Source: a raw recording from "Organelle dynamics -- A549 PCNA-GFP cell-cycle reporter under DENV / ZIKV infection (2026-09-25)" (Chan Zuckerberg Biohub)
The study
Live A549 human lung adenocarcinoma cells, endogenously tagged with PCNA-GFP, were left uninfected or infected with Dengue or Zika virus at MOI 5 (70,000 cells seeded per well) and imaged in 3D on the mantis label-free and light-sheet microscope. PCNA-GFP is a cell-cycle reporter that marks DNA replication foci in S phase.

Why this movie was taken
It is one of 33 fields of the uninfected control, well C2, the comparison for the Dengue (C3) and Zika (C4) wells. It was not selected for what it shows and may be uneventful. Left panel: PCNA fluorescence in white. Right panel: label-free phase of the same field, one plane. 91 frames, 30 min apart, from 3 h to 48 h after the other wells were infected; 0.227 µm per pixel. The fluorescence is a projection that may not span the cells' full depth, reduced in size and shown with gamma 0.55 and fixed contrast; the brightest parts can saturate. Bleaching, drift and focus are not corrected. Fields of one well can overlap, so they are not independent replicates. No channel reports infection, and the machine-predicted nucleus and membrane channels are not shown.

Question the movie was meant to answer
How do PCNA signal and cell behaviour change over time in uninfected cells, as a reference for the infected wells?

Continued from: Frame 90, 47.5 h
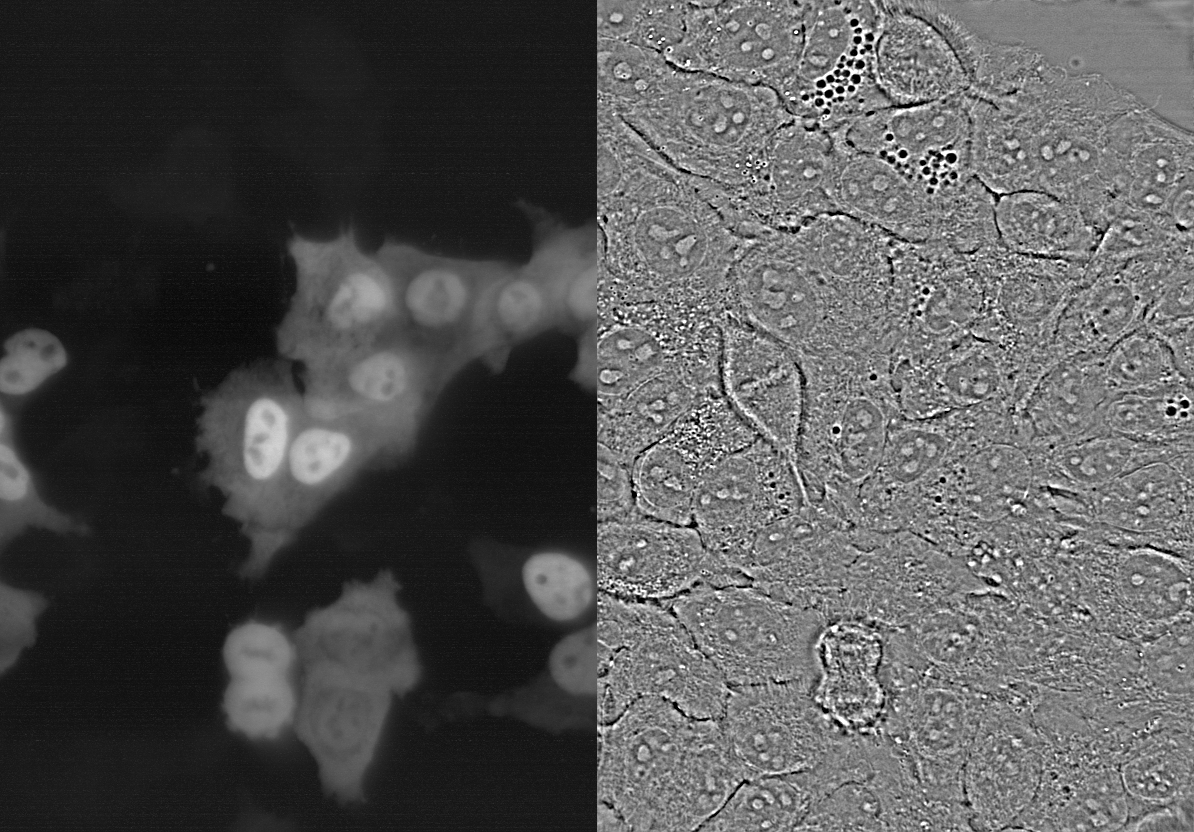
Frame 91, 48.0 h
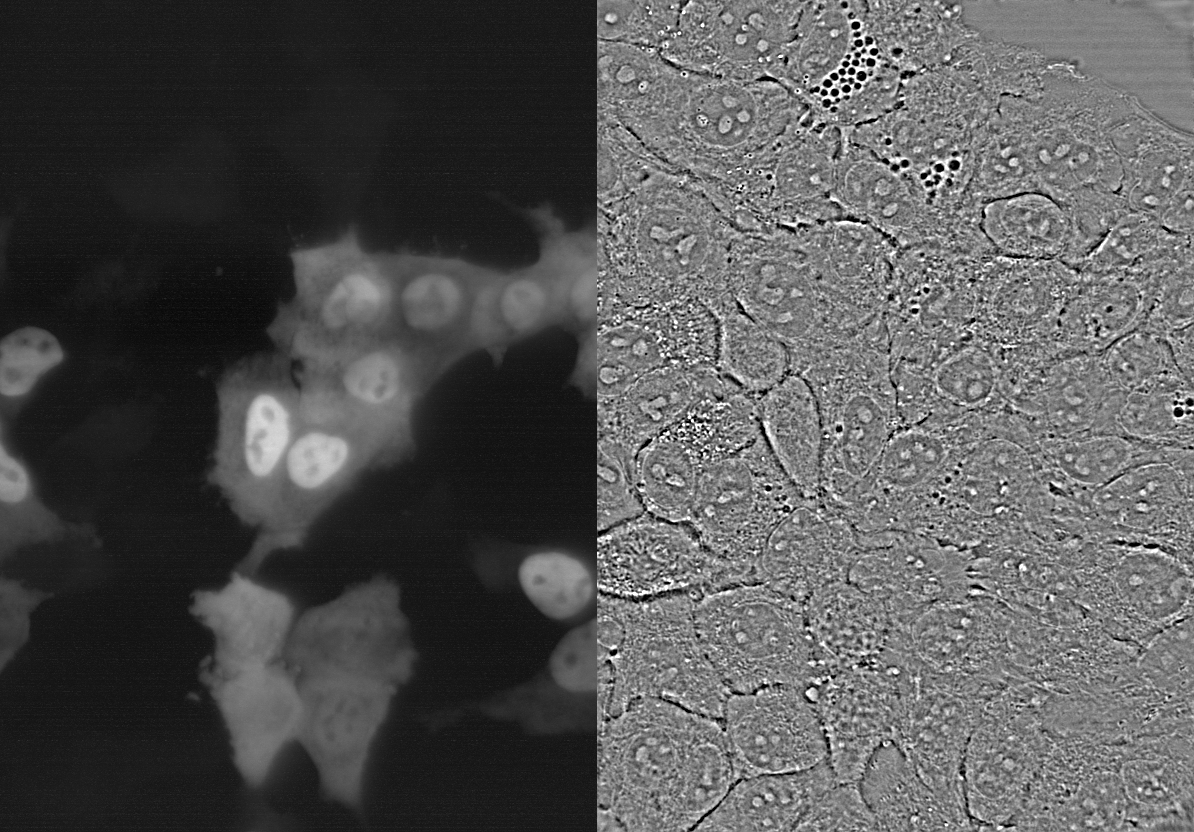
The left young cell completes cytokinesis, and its daughters flatten within 30 min of being caught cleaving. Both now have ragged, spreading edges, with small blebs near their junction. The dark chromosome bars are gone and PCNA is nearly even through each cell, so chromatin is probably decondensing before import has refilled the new nuclei. The neighbouring pair, at least 1.5 h after division, shows only faint nuclear outlines and, in the lower cell, nucleolar shadows; nuclear structure therefore returns before strong PCNA enrichment.

The spindle-shaped PCNA-dim cell has also divided: two smooth, separate bodies lie end to end where its plate was. That confirms the plate was metaphase and that this cell divided without an observed fully rounded stage, although 30 min sampling could miss brief rounding.

The bright central pair remains without foci. Vacuolated cells persist beside dividing ones, so this uninfected reference still proliferates at 48 h despite crowding and vacuolation.

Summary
Uninfected A549 cells cycle asynchronously, and PCNA reports each transition. It is smooth in G1 and G2, gathers into foci as clamps load at S phase, coarsens into late-S clusters, then unloads. At mitosis it fills the cell as the nuclear envelope breaks down, and it later re-enters the new nuclei.

Two replicating central cells (3 h) divided by 9 and 11 h. Three of their daughters began S at 17 to 21 h and divided between 30 and 36 h; the fourth formed no foci through 48 h. The lower sisters entered S together near 6 h but divided about 1 h apart, at 22.5 and 23.5 h. The left sister's two daughters entered S at 30 and 33 h and divided at 46.5 to 48 h. In followed cells, S lasted about 11 to 15 h and S exit to division usually 1.5 to 2.5 h, but about 4 h in two. G1 varied most, from about 6.5 h to more than the time available. PCNA-dim cells also divided repeatedly, several showing chromosome plates without fully rounding. Open area fell from about 17% to 3% of the field.

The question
The movie answers this partly. Uninfected cells show repeated, orderly PCNA cycles without a shared arrest: foci at 3 h, new daughters at 13 h, mixed stages at 22.5 h, late-S foci clearing at 33 to 34 h, and cleavage at 47.5 to 48 h. A minority of daughters stay smooth for a day or more, so a missing S phase is not by itself a virus effect. Cells crowd, migrate, divide and respread, and I saw no clear death. Infected wells could be compared for S length, delayed division, lost foci or death. The limits are one field, few bright cells, some lineages lost at the edges and 30 min sampling. Fixed contrast, saturation, brief illumination dips (3.5 and 8 h) and uncorrected bleaching make intensity trends unreliable. No comparison with virus is possible here.

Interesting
1. Daughters rebuild nuclear PCNA at different rates, even as sisters. The upper-left central cell divided near 31.5 h; one daughter had more PCNA in the nucleus than the cytoplasm by 36 h, the other only by about 45 h. The notched cell's daughter concentrated it almost at once. Import, retention or inherited PCNA amount may differ, and overlapping cells blur the projection. The difference is fairly clear, the cause unknown. Tracking nuclear-to-cytoplasmic PCNA in full 3D alongside an independent import reporter would test this.

2. Sisters can separate in G1. One central daughter stayed smooth from 9 to 48 h while the other three entered S after 6.5 to 10 h, and daughters of the lowest cell and right lower sister stayed smooth for about 27 and 24 h. In other work a fraction of unperturbed A549 cells leaves mitosis with low CDK2 activity, less often without p21 (PMC11876327), and in RPE1 cells S-phase damage raises p21 and can arrest one sister alone (PMC5364389). Crowding is an alternative, but neighbours kept cycling. Confidence in the long smooth state is good, in its cause low. CDK2-activity and p21 reporters, with lineage tracking, would test it.

3. PCNA-dim cells formed dark vesicles without virus. At left centre they were present at 3 h, swelled by 13 h, shrank by 20.5 h, and the cell divided at 22.5 h; near the free edge they multiplied from about 35 h and persisted. Similar clusters appear late in two other uninfected fields of this well. Swollen endosomes, macropinosomes or lipid droplets could explain them, prompted by crowding, nutrient depletion or light. Their presence is certain, their identity is not. Dextran uptake, LAMP1 and lipid dyes, with fresh-medium and unilluminated controls, would distinguish these.

